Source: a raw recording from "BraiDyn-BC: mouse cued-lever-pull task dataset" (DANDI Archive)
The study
Wide-field calcium imaging of the dorsal cortex in 25 mice over 15 sessions of training to pull a lever with the right forelimb within 1 s of a tone and hold it for water. The mice were also imaged at rest and, under anaesthesia, during sensory stimulation.

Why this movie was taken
It is one of many recordings made to link cortical activity to behaviour; this excerpt was not chosen for its content. Awake, head-fixed male VG1-GC#124 (VGluT1-Cre::Ai162, 102 days), training day 1. GCaMP6s in excitatory neurons, through intact skull: population activity, not single cells. Olfactory bulbs top, visual cortex bottom, left hemisphere left. Left panel: blue-excited fluorescence, fixed contrast. Right panel: blue minus violet dF/F against each pixel's 25th percentile in the clip, -5.1% (black) to +21.7% (white); some blood-flow signal may remain on vessels. 199 frames, 0 to 59.4 s, about 0.3 s apart, each averaging 9 raw frames. Motion-corrected by the authors; no bleaching correction. Scale not recorded. Tones (0.2 s): 3.8, 8.7, 12.8, 26.3, 31.0, 35.8, 40.7, 49.9, 58.1 s; those at 12.8 and 40.7 s led to successful pulls, with water at 13.7 and 41.5 s. Other pulls: 18.2-22.4 (intermittent), 27.5, 44.9-45.8, 52.0-54.3 s. Main licking: 13.3-20.2, 40.7-46.4, 51.0-52.8 s.

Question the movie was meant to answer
How, if at all, does activity across the dorsal cortex vary with tones, pulls, licking, water and body movement early in training?

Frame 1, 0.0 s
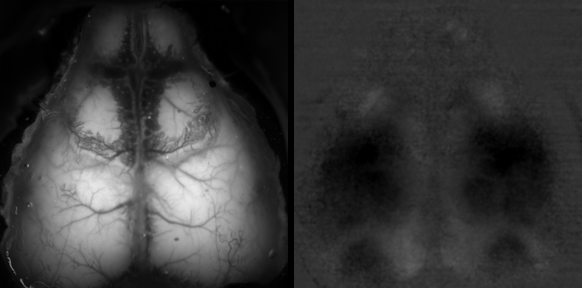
The dorsal cortex of both hemispheres is being filmed through the skull, from the olfactory bulbs back past frontal motor and parietal somatosensory areas to visual cortex, with the sagittal sinus and its tributary veins absorbing light along and beside the midline. Excitatory neurons carry GCaMP6s, so spiking that admits calcium brightens the tissue. Each pixel pools many cell bodies, dendrites and axons, and the indicator's slow decay outlasts the spikes. From other work, these areas are linked across the callosum and through the thalamus, and movement and arousal engage much of the sheet at once. On this first training day, tones, pulls, licks and water test which areas respond before the task has been learned.

Before any tone, the cortex is in a low-activity but regionally uneven state. Broad lateral parietal territories, probably limb and whisker somatosensory cortex, lie below their own 25th-percentile baseline on both sides, as do smaller patches in probable visual cortex. Anterolateral frontal cortex and posteromedial cortex, probably retrosplenial and adjoining visual areas, sit slightly above theirs. The near-symmetry fits shared bilateral drive, and the low sensory signal probably reflects stillness, though one frame cannot exclude a lull after earlier activity or residual haemodynamics.

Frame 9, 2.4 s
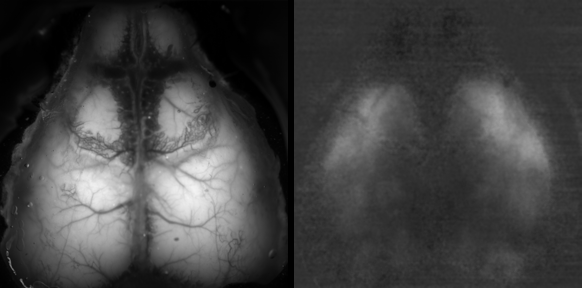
Activity has shifted from medial to anterolateral cortex without any tone, so this is internally driven or movement-related. Retrosplenial and medial frontal cortex brightened briefly along both sides of the midline at about 0.3 s, and the posteromedial part faded to near baseline by 2.1 s. From about 1.2 s, excitatory neurons in anterolateral frontal cortex, probably including licking-related motor areas, became more active in both hemispheres. By 2.1 s the signal had extended back along the lateral margin into probable mouth and face somatosensory cortex, more strongly on the right, with a weaker rise behind it by 2.4 s.

The front-to-lateral order could reflect motor cortex recruiting sensory partners through corticocortical axons, or facial movement returning sensory input through thalamus. No pull or main lick bout is listed here, so small orofacial or whisker movements are only a guess. Parietal and visual areas meanwhile recovered to around baseline, showing that their initial low state was transient.

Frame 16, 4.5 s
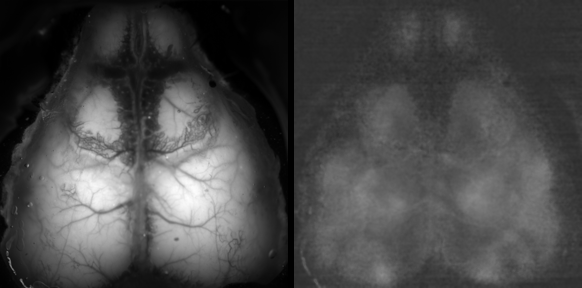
The cortex switches from a restricted lateral pattern to a broad bilateral one shortly after the 3.8 s tone, just as the mouse touches the lick spout. Before it, activity continued backward along the lateral margin into probable whisker somatosensory cortex by 3.0-3.6 s, while anterolateral frontal cortex waned. At 3.9 s the front, probably face-related part of this band fell by about half, while the whisker foci held. At 4.2 s a diffuse rise spanned frontal, parietal and midline cortex, and by 4.5 s it had strengthened in paired medial parietal patches, probably limb or trunk somatosensory cortex, in posterior patches of probable visual cortex, and in the olfactory bulbs.

Lick contacts at 4.2-4.6 s coincide with this spread, which is wider than a purely auditory response; auditory cortex lies at or beyond the lateral edge of view. Licking, with its arousal, sensory feedback and sniffing, may drive it as much as orienting or startle. Vessel outlines appearing at 4.2 s suggest slight brain motion or blood-flow residue, so some of the diffuse rise may not be calcium. One trial cannot separate the tone from the lick.

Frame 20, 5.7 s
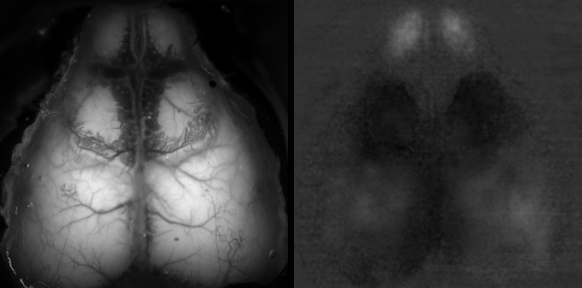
The cortical response collapses from front to back within about a second of the last lick contact at 4.6 s, while the olfactory bulbs become more active, so the two are under separate drive. Posterior and lateral cortex, probably visual areas and stronger on the right, peaked around 4.8-5.1 s. Frontal motor cortex had faded by 5.1 s, fell below baseline by 5.4 s and sank further by 5.7 s in both hemispheres. The paired medial parietal patches, probably limb or trunk somatosensory cortex, faded slightly later, leaving a weak right lateral remnant.

The bulb signal climbed until about 5.4 s and was still high at 5.7 s. This probably reflects mitral and tufted cells driven by sniffing or an odour around the lick, though breathing was not shown. The frontal undershoot probably combines withdrawn excitatory drive with blood-volume increase after activation, which absorbs light and may be incompletely corrected. Recorded body movement stayed below the session average (0.7 over 4-6 s), so the end of licking is a likelier trigger than the end of a large body movement.

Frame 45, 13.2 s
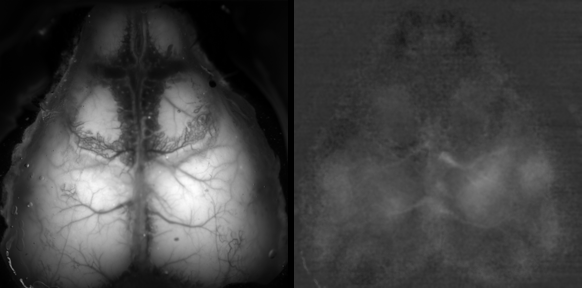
The cortex goes through a deep quiet phase, repeats its earlier frontal-to-lateral sequence, and then enters the rewarded trial. By 6.9 s, lateral sensorimotor and visual areas were well below baseline in both hemispheres, while retrosplenial and midline cortex were spared and the bulbs had quieted. Body movement was only about 0.2 of the session average from 6 to 12 s, so stillness and low arousal fit, with residual blood volume possible.

Anterolateral frontal neurons were already rising at 8.1-8.4 s, before the 8.7 s tone. They peaked around the tone, dipped sharply by 9.3 s, then recovered from 9.6 s, with activity extending backward into probable face cortex by 10.5 s. The dip could follow the tone or belong to the cycle. By 12.0 s frontal cortex had fallen and right parietal and lateral somatosensory foci were rising, again before a tone. The restricted sequence therefore looks self-generated or tied to small movements. No licking followed the 8.7 s tone, and no broad spread did either.

At 13.2 s, as licking begins and before the pull and water at 13.7 s, parietal activity is broader and strongest on the right. No pull has yet been recorded, so whole-body movement or preparation probably contributes. Bright vessels indicate some motion or blood-flow residue.

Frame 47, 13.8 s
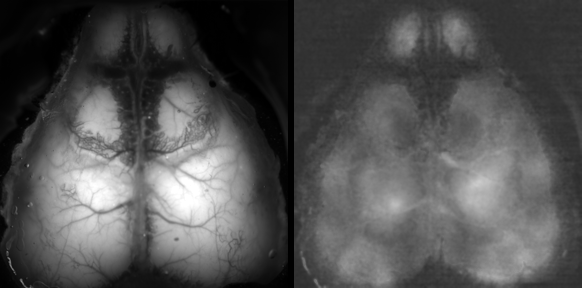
The cortex goes from a mainly parietal response to near-global bilateral activation as licking begins, just before the pull and water arrive together at 13.7 s. By 13.5 s, excitatory activity has intensified in paired parietal patches, probably limb or trunk somatosensory cortex, and has risen in lateral sensory, posterior visual and frontal motor areas. By 13.8 s most of the sheet is elevated, while medial frontal and retrosplenial zones lag. The olfactory bulbs climb steeply, from about baseline to strongly active, consistent with sniffing around licking.

The rise by 13.5 s precedes the recorded pull, so it fits licking from 13.3 s, arousal, body movement or preparation better than pull feedback. Water may sustain the spread rather than start it, though frame averaging blurs the boundary and the pull shares its timing. The parietal focus remains broader and stronger on the right, against a simple right-forelimb signal and for whole-body or postural movement. Vessel contrast barely changes while surrounding tissue brightens, so vascular residue alone cannot explain the increase.

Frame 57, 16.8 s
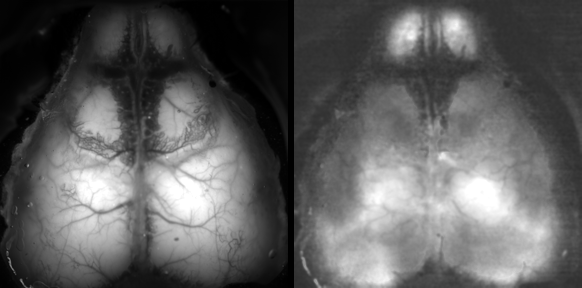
The cortex narrows from near-global activation to a sustained bilateral parietal and posterior state as licking continues, pauses and resumes. Frontal and lateral face-related areas peak near 14.1 s and lose about half their signal by 15.6 s along with the olfactory bulbs, while licking runs to 15.9 s. Continuous licking therefore does not by itself hold these regions at their peak; the initial burst probably added arousal, sniffing or licking onset.

The parietal patches, probably hindlimb or trunk somatosensory cortex, instead strengthen, too long for indicator decay alone. Body movement was recorded at 2.5-2.9 times the session average from 14 to 18 s, so whole-body or postural movement is a likely drive. On the right a second focus in front and lateral, probably forelimb cortex, stands out by 14.4-15.0 s and has evened out with the left by 16.8 s. With no pull listed then, left-limb movement could explain it.

By 15.9 s activity extends from these patches toward posterolateral cortex, probably association or higher visual areas. At 16.8 s, as licking resumes, the bulbs, posterior cortex and, weakly, frontal cortex rise again, suggesting renewed sniffing and arousal. Vessels brighten too, so motion or blood flow may inflate this last rise.

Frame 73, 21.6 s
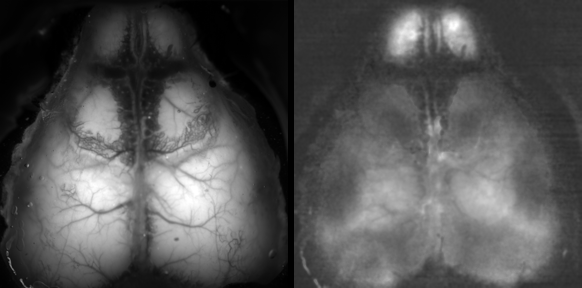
The cortex holds its bilateral parietal state through a second lick bout and into the intermittent pulls, then partly lets go while pulling is still listed. The paired patches, probably hindlimb or trunk somatosensory cortex, and the band running from them to posterolateral cortex stay active to 20.7 s, fluctuating with a high point near 18.3 s, and are clearly weaker on both sides by 21.6 s. Licking stopped at 20.2 s, but recorded body movement reached its highest so far over 20-22 s (3.3 times the session average). Settling posture therefore explains the fall poorly; the loss of licking, waning arousal or adaptation are likelier, smoothed by indicator decay.

The pulls at 18.2 and 19.7 s bring no distinct left forelimb focus. Probable forelimb areas are nearly equal on the two sides, while the hindlimb or trunk patch remains stronger on the right. Untrained pulling is therefore probably embedded in whole-body movement. Small lateral foci, clearer on the right at 17.7 and 19.2 s, may be face or secondary somatosensory cortex.

The bulbs fall by more than half by 18.0 s, return at 18.6 s as licking resumes, dip again by 19.2 s and are strong at 21.6 s, possibly tracking sniffing. Vessels brighten at 18.6 and 21.6 s, so motion or blood flow may contribute.

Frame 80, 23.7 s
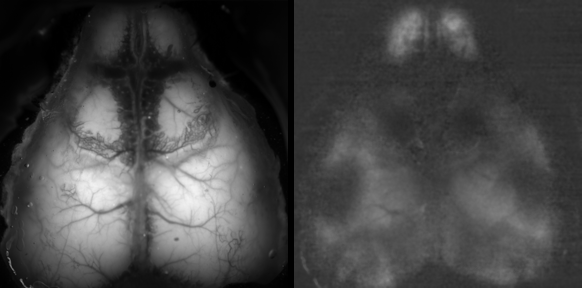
The cortex revives briefly around the last pulls and a short lick contact at 21.7-22.0 s, then releases its long parietal state once they stop. By 22.2 s the paired parietal patches are still active, and frontal, face and probable forelimb areas have risen on both sides, so the weakening at 21.6 s was only partial. The forelimb signal is somewhat larger on the right, but so are frontal and face areas through most of the movie, so this excess does not by itself point to the left limb. Posterolateral foci, probably association or higher visual cortex, stand out on both sides at 22.8 s.

After the listed pulls end at 22.4 s, frontal motor areas fade first, reaching about baseline by 23.4-23.7 s, while the parietal and posterolateral signals fall over about a second. Body movement also falls, to 1.5 times the session average over 22-24 s, which fits withdrawn movement or arousal drive smoothed by indicator decay. Bilateral anterolateral bands, probably mouth or whisker somatosensory cortex, outlast their surroundings, possibly reflecting continued facial movement. The bulbs dim more slowly, suggesting sniffing partly persists. Midline vessel brightness vanished by 21.9 s while tissue stayed active, so the later decline is mainly not vascular.

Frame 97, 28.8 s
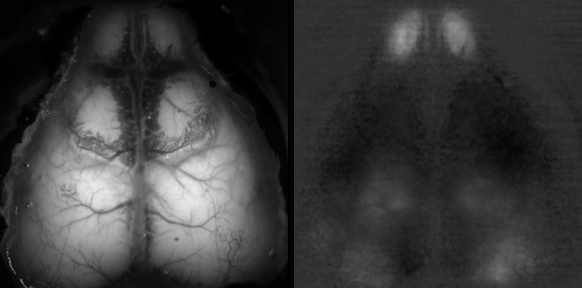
The cortex settles after the pulls, then repeats the sequence seen near 4 s, again with a tone followed at once by licking. By 24.6 s the olfactory bulbs and parietal patches have quieted, and lateral bands, probably whisker or face somatosensory cortex, stay weakly active to 26.4 s. At 26.7 s, 0.4 s after the tone and exactly as lick contacts begin, excitatory neurons in frontal motor, parietal, posterior visual and lateral cortex rise together on both sides, along with the bulbs. Vessels flare in the same frame, so motion or blood flow probably inflates it, but they fade by 27.0 s while tissue stays active.

By 27.9 s frontal activity has waned, while the bulbs and posterior cortex, stronger on the right, have intensified. By 28.8 s frontal and lateral sensorimotor areas are below baseline, leaving weak parietal and posterior signals and active bulbs. The pull at 27.5 s brings no distinct left forelimb focus.

Licking, arousal and sniffing could explain this, with orienting and movement preparation also possible. The undershoot may include residual blood volume. Lick contacts accompanied both this spread and the one near 4 s, whereas the 8.7 s tone brought neither licking nor a spread, so the tone alone is probably not sufficient.

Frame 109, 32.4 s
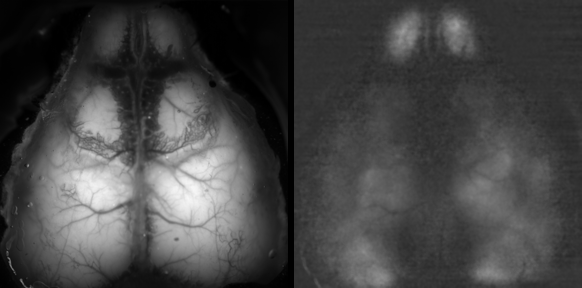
The cortex settles, enters a restricted lateral state, then becomes broadly active after the 31.0 s tone as the mouse makes a short lick bout without pulling. The olfactory bulbs fall to about baseline by 30.6 s. Before the tone, lateral foci, probably whisker somatosensory cortex, rise on the left by 30.0 s and on both sides by 30.6 s, with weak paired medial frontal foci. Co-activation of whisker sensory and motor cortex during whisking is a plausible guess.

A first rise at 31.2-31.5 s brackets lick onset at 31.4 s. By 31.8 s the bulbs have jumped and activity spans both hemispheres, strongest in posterior, probably visual, cortex. By 32.4 s parietal limb or trunk patches sharpen, with a probable forelimb focus clearer on the right, and recorded body movement rises from 0.7 to 1.4 times average over 32-34 s. Vessels brighten at 31.2-31.8 s but fade while tissue stays active, so blood flow or motion cannot explain it all.

This is the third tone-then-lick spread, after 3.8 and 26.3 s. It shows that lever pulling is unnecessary, but it does not separate the tone from licking and the arousal that comes with it.

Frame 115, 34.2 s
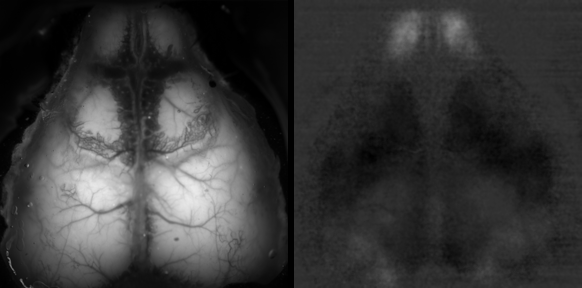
The cortex shuts down from front to back in the two seconds after the last lick contact at 32.1 s, repeating the collapses near 5.7 and 28.8 s. The parietal patches, probably limb or trunk somatosensory cortex, peak at about 32.7 s while frontal motor cortex is already fading to baseline. By 33.3 s anterolateral frontal and lateral sensory cortex, probably face or whisker areas, fall below baseline, slightly deeper on the left. The parietal patches fade gradually through 33.9 s, and posterolateral foci, probably higher visual cortex, hold to 33.6 s before dimming. The bulbs stay strongly active to 33.9 s and weaken only at 34.2 s, so sniffing probably outlasts the cortical response.

By 34.2 s the undershoot is deepest in frontal and lateral cortex, not in the posterior and parietal areas that responded most strongly. Local blood-volume increase alone therefore explains it poorly; withdrawn excitatory drive probably contributes, as licking has stopped and recorded body movement halves, from 1.4 times average over 32-34 s to 0.7 over 34-36 s.

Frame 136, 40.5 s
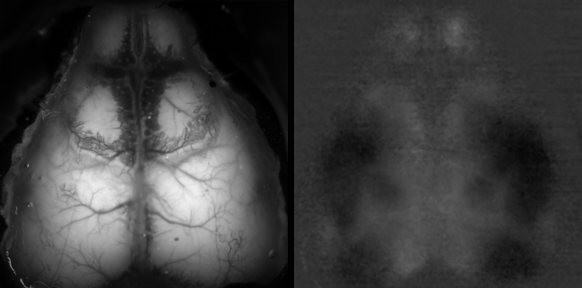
The cortex enters a quiet, front-weighted state that the 35.8 s tone does not break. Anterolateral frontal neurons are already active on both sides by 35.4 s, while limb, whisker and visual areas sink well below baseline and the bulbs fall quiet. By 36.3 s frontal activity is stronger and extends backward along the lateral margin, filling probable mouth and face cortex by 37.5 s, left more than right. It then retreats to medial frontal cortex, with weak probable whisker foci by 39.3-39.6 s. Retrosplenial cortex flares briefly at about 37 s, falls back to or below baseline by 38-39 s, and rises again from 39.6 s; posterior visual areas rise alone for a moment at 39.0 s.

This slow sequence repeats those near 1-4 and 8-11 s, again with no lick contact and body movement near half the session average, favouring an internally generated or small orofacial cycle. Opposite signals in neighbouring areas argue against uniform arousal or blood flow. Neither the 8.7 s tone nor this one was followed by licking, and neither brought a spread. The mouse's response, or the cortical state that decides it, therefore probably matters more than the sound.

At 40.5 s the bulbs rise, right more than left, possibly with sniffing; averaging blurs their timing against the 40.7 s tone and licking.

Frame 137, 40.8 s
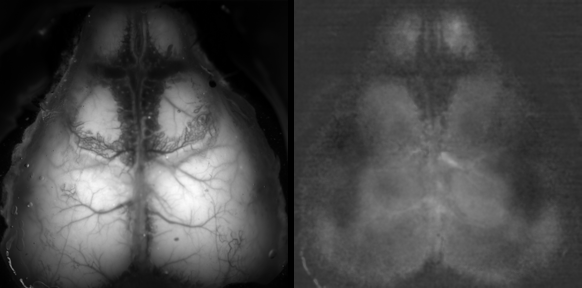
The cortex breaks out of its quiet, front-weighted state within one frame, as the 40.7 s tone and licking begin together. Excitatory activity rises on both sides in frontal motor, medial parietal and posterolateral areas, the last probably higher visual cortex, and visual cortex recovers from below baseline to slightly above it. The olfactory bulbs, already rising on the right, are now strong on both sides, consistent with sniffing. Lateral cortex, probably whisker and face somatosensory areas, recovers but stays near or below baseline, so orofacial feedback is not leading this spread.

Orienting, arousal and preparation for licking or pulling could all contribute; shared onset and averaging prevent separating them. A right tributary vein and the midline junctions brighten sharply, so brain motion or blood flow probably inflates part of the rise, suggesting abrupt movement. The preceding state resembled those at the ineffective 8.7 and 35.8 s tones, so the restricted pattern alone does not decide whether a spread follows. What differs here is that the mouse licks.

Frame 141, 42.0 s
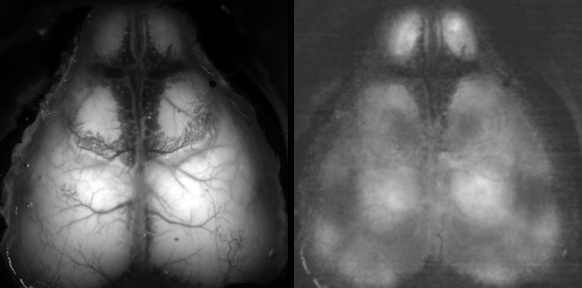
The cortex builds on the tone- and lick-linked spread in two steps, with the second following the pull and water, which coincide at 41.5 s. By 41.1 s the parietal patches, probably hindlimb or trunk somatosensory cortex, and the posterolateral and posterior visual areas have strengthened. Paired lateral foci, probably whisker or secondary somatosensory cortex, flare at 41.1 s and then hold while their surroundings catch up, fitting facial movement. The parietal patches keep climbing, more strongly on the right, and do so before the pull, so right-forelimb feedback cannot have started the climb.

Frontal activity changes little until 41.7 s, then at 42.0 s anterolateral frontal and lateral sensorimotor areas rise together on both sides and the bulbs peak for this bout. Licking was already under way, so water contact, more vigorous licking, the pull or reward-related arousal may have added this step, though one trial cannot separate them. Small paired frontal zones lag behind. The vein signal fell by 41.1 s while tissue brightened, so the first spread is mainly not vascular, but it had partly returned by 41.7-42.0 s and may inflate the second step.

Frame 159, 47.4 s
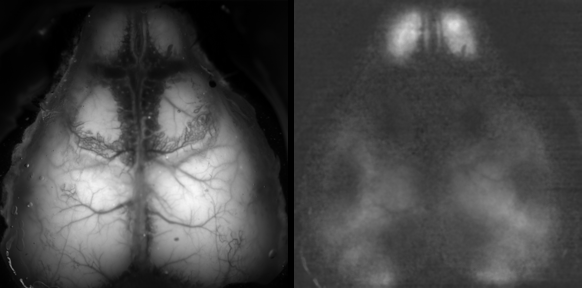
The cortex repeats its course from the first success: a brief global step narrows to a sustained parietal state, which lets go when licking and pulling stop. By 42.9 s frontal and lateral activity has dropped although licking continues, so the step after pull and water was transient. The paired patches, probably hindlimb or trunk somatosensory cortex, meanwhile peak near 42.6 s, with activity on the right reaching forward into probable forelimb cortex. Body movement was recorded at 2.5-2.8 times the session average from 42 to 46 s, which strengthens the link between this state and postural or whole-body movement.

By 44.7 s the patches join an oblique band to probable posterolateral association or higher visual cortex, and frontal areas partly recover. This coincides with licking resuming at 44.5 s and slightly precedes the pull at 44.9 s. No distinct left forelimb focus appears. Vessels brighten too, so motion or blood flow may inflate that rise.

After pulling and licking end by 46.4 s, frontal cortex returns to about baseline by 47.4 s, leaving weak parietal, lateral and posterior activity. The olfactory bulbs, which dipped around 43 s, remain strong, so sniffing or odour drive probably outlasts licking.

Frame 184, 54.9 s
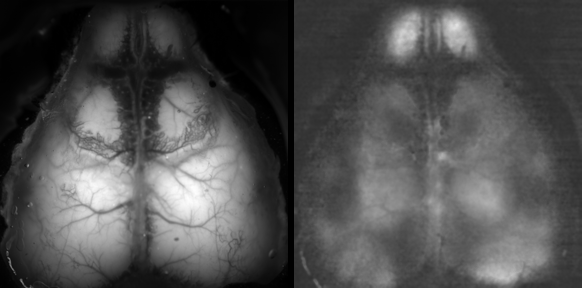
The cortex quiets, then re-enters the broad state with licking and pulling, this time without listed water. Frontal motor areas sink below baseline and the olfactory bulbs dim sharply by 48.6 s. Weak lateral foci, probably whisker somatosensory cortex, remain on both sides at 49.8 s. After the 49.9 s tone nothing broad follows for a second; frontal and face areas instead dip slightly by 50.4-50.7 s.

At 51.0 s, as licking begins, much of the cortex and the bulbs have risen only modestly. Bright midline and right tributary veins suggest abrupt movement or blood flow. By 52.5 s, during the pull, frontal, parietal limb or trunk, and posterior visual areas are strongly active, and the vessel signal has largely gone. Licking and pulling both stop at 52.8 s, and frontal activity falls to near baseline by 53.7 s while parietal and posterolateral areas, also declining, stay elevated. A broad state ending this way needs no reward, which weakens the reward link suggested after the two successes; licking, body movement and arousal are likelier drivers.

From 54.3 s frontal cortex rises again with a second brief pull (54.1-54.3 s) and a lick contact at 54.7-54.9 s, though returning vessel brightness may inflate it. No distinct left forelimb focus appears.

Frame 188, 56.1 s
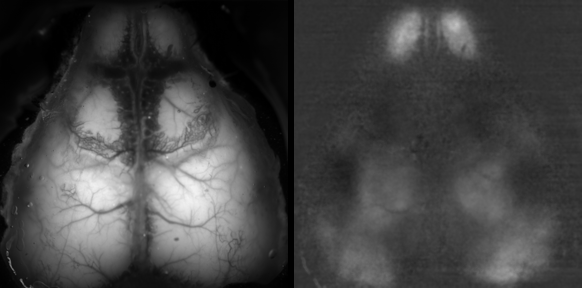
The cortex shuts down again, front slightly ahead of back, about a second after the last lick contact at 54.9 s and 6 s after the tone. This order therefore looks like a general way of leaving the active state rather than a tone-timed response, and probably reflects withdrawal of licking, movement or arousal drive. At 55.2 s frontal, parietal and posterior neurons remain active although the midline vessel signal has vanished, so the frontal rise at 54.9 s was not just vascular.

Frontal motor cortex then fades to about baseline by 55.8 s, with parts below it at 56.1 s. Lateral cortex, probably whisker or secondary somatosensory areas, also drops below baseline, more deeply on the left. The neighbouring parietal limb or trunk patches, starting from a higher level, take longer to reach baseline, and posterolateral, probably visual, cortex holds to 55.5 s before dimming. Such local differences argue against a uniform blood-volume effect. The olfactory bulbs stay strong to 55.8 s and have dimmed only partly by 56.1 s, so sniffing or odour drive probably outlasts the cortical activity.

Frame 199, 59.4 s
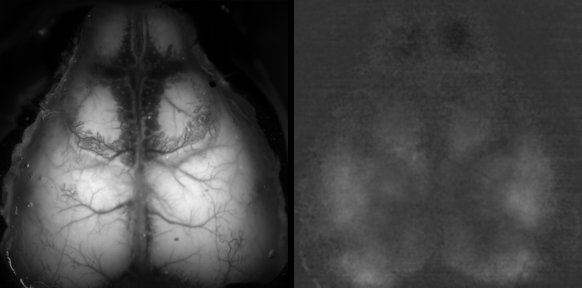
The cortex finishes shutting down, then settles into a restricted frontal and lateral state that the 58.1 s tone does not visibly turn into a broad response. At 56.7 s frontal motor and left lateral cortex are deepest below baseline. By 57.3 s paired medial frontal zones have risen weakly and the olfactory bulbs are nearly quiet, suggesting that sniffing or odour drive has subsided.

Lateral bands, probably whisker somatosensory cortex, begin rising by 57.6 s, before the tone, and strengthen through 58.8 s, more strongly on the right. Their pairing with medial frontal activity again fits whisking, though whiskers were not shown. The quick reversal of the lateral undershoot favours changing neural drive over slow blood-volume change.

At 59.4 s, 1.3 s after the tone, the bulbs are at or below baseline and only lateral, posterior visual and weak frontal signals remain. A similar state preceded the 31.0 s tone, which licking and a spread followed; here no lick contact is recorded. Cortical pattern alone therefore does not predict a spread, and whether the mouse licks probably matters more.

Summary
Excitatory neurons across the dorsal cortex move between restricted quiet states and broad bilateral activation, probably through callosal and thalamic links plus shared arousal and movement drive. In quiet periods without licking, anterolateral frontal activity rose and spread back along the lateral margin (about 1-4, 8-11 and 35-39 s) while other areas stayed low. Broad activation came with lick onset, usually within a frame or two: after the tones at 3.8, 12.8, 26.3 and 31.0 s, with the tone at 40.7 s, and with licking at 51.0 s, a second after the 49.9 s tone. At 12.8 s some parietal activity was already rising before the tone.

Long periods of licking, pulling and raised body movement narrowed it to paired parietal patches, probably hindlimb or trunk somatosensory cortex, with posterolateral areas (14.4-22.2, 42.9-45 s). After short bouts frontal cortex shut down 0.3-0.9 s before parietal cortex (5.4-5.7, 28.2-28.5, 33.0-33.9 s); near 47 and 53.7 s the two fell together, from different heights. The movie ended in a quiet state with weak lateral and posterior activity.

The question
The movie answers this partly. Activity varies most clearly with licking and body movement. The probable hindlimb or trunk patches follow the load sensor closely (correlation 0.93 over 2 s means), frontal cortex less so (about 0.6). Tones were followed by broad activity when the mouse also licked, and not at 8.7, 35.8 or 58.1 s, when it did not; after 49.9 s the rise waited for licking. In a session from another mouse, licks without a tone brought similar rises and an unlicked tone brought none. A tone effect apart from licking is therefore not shown, though the tone may prompt the lick. Pulls were not needed (3.8, 31.0 s) and gave no distinct left forelimb focus. Activity was often stronger on the right, in frontal and face as well as limb areas, so only the strong right forelimb focus near 15 s hints at left-limb movement. Licking alone did not hold frontal activity high (15.3, 42.9 s). Pull and water coincided at 13.7 and 41.5 s, so the added step at 42.0 s cannot be assigned to water. These are correlations, and other work also finds widespread cortical activity largely tied to movement [PMC8285666]. Surface vessels brightened at most lick onsets; movement can raise apparent fluorescence even of a calcium-insensitive protein [PMC12119086], so the first frames of each rise may be inflated.

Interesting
1. The olfactory bulbs often stay active while cortex shuts down (5.7, 28.8, 33.9 s), and are at or below baseline at 59.4 s. Their signal follows licking by about 1.2 s, cortex by 0.3-0.9 s. This could reflect sniffing that outlasts licking. I am confident of the dissociation, but only moderately of the cause, as odour or motion could contribute. Record breathing, then block the nostrils or control odours.

2. Frontal and lateral areas fall below baseline while the most active parietal and posterior areas fade slowly (28.8, 34.2 s). Local blood volume alone explains this poorly; withdrawn thalamic or neuromodulatory drive might. I am confident of the order after short bouts, less of the mechanism. Compare the violet channel, a calcium-insensitive control indicator, and electrical recordings with pupil tracking.

3. A slow frontal-to-lateral sequence recurs without pulls or lick contacts, with body movement at 0.2-0.5 of average, across the tones at 8.7 and 35.8 s. It could be intrinsic or follow small orofacial movements. My confidence is moderate, from three examples. Align face video with rest recordings, then silence frontal cortex and see whether lateral activity persists.

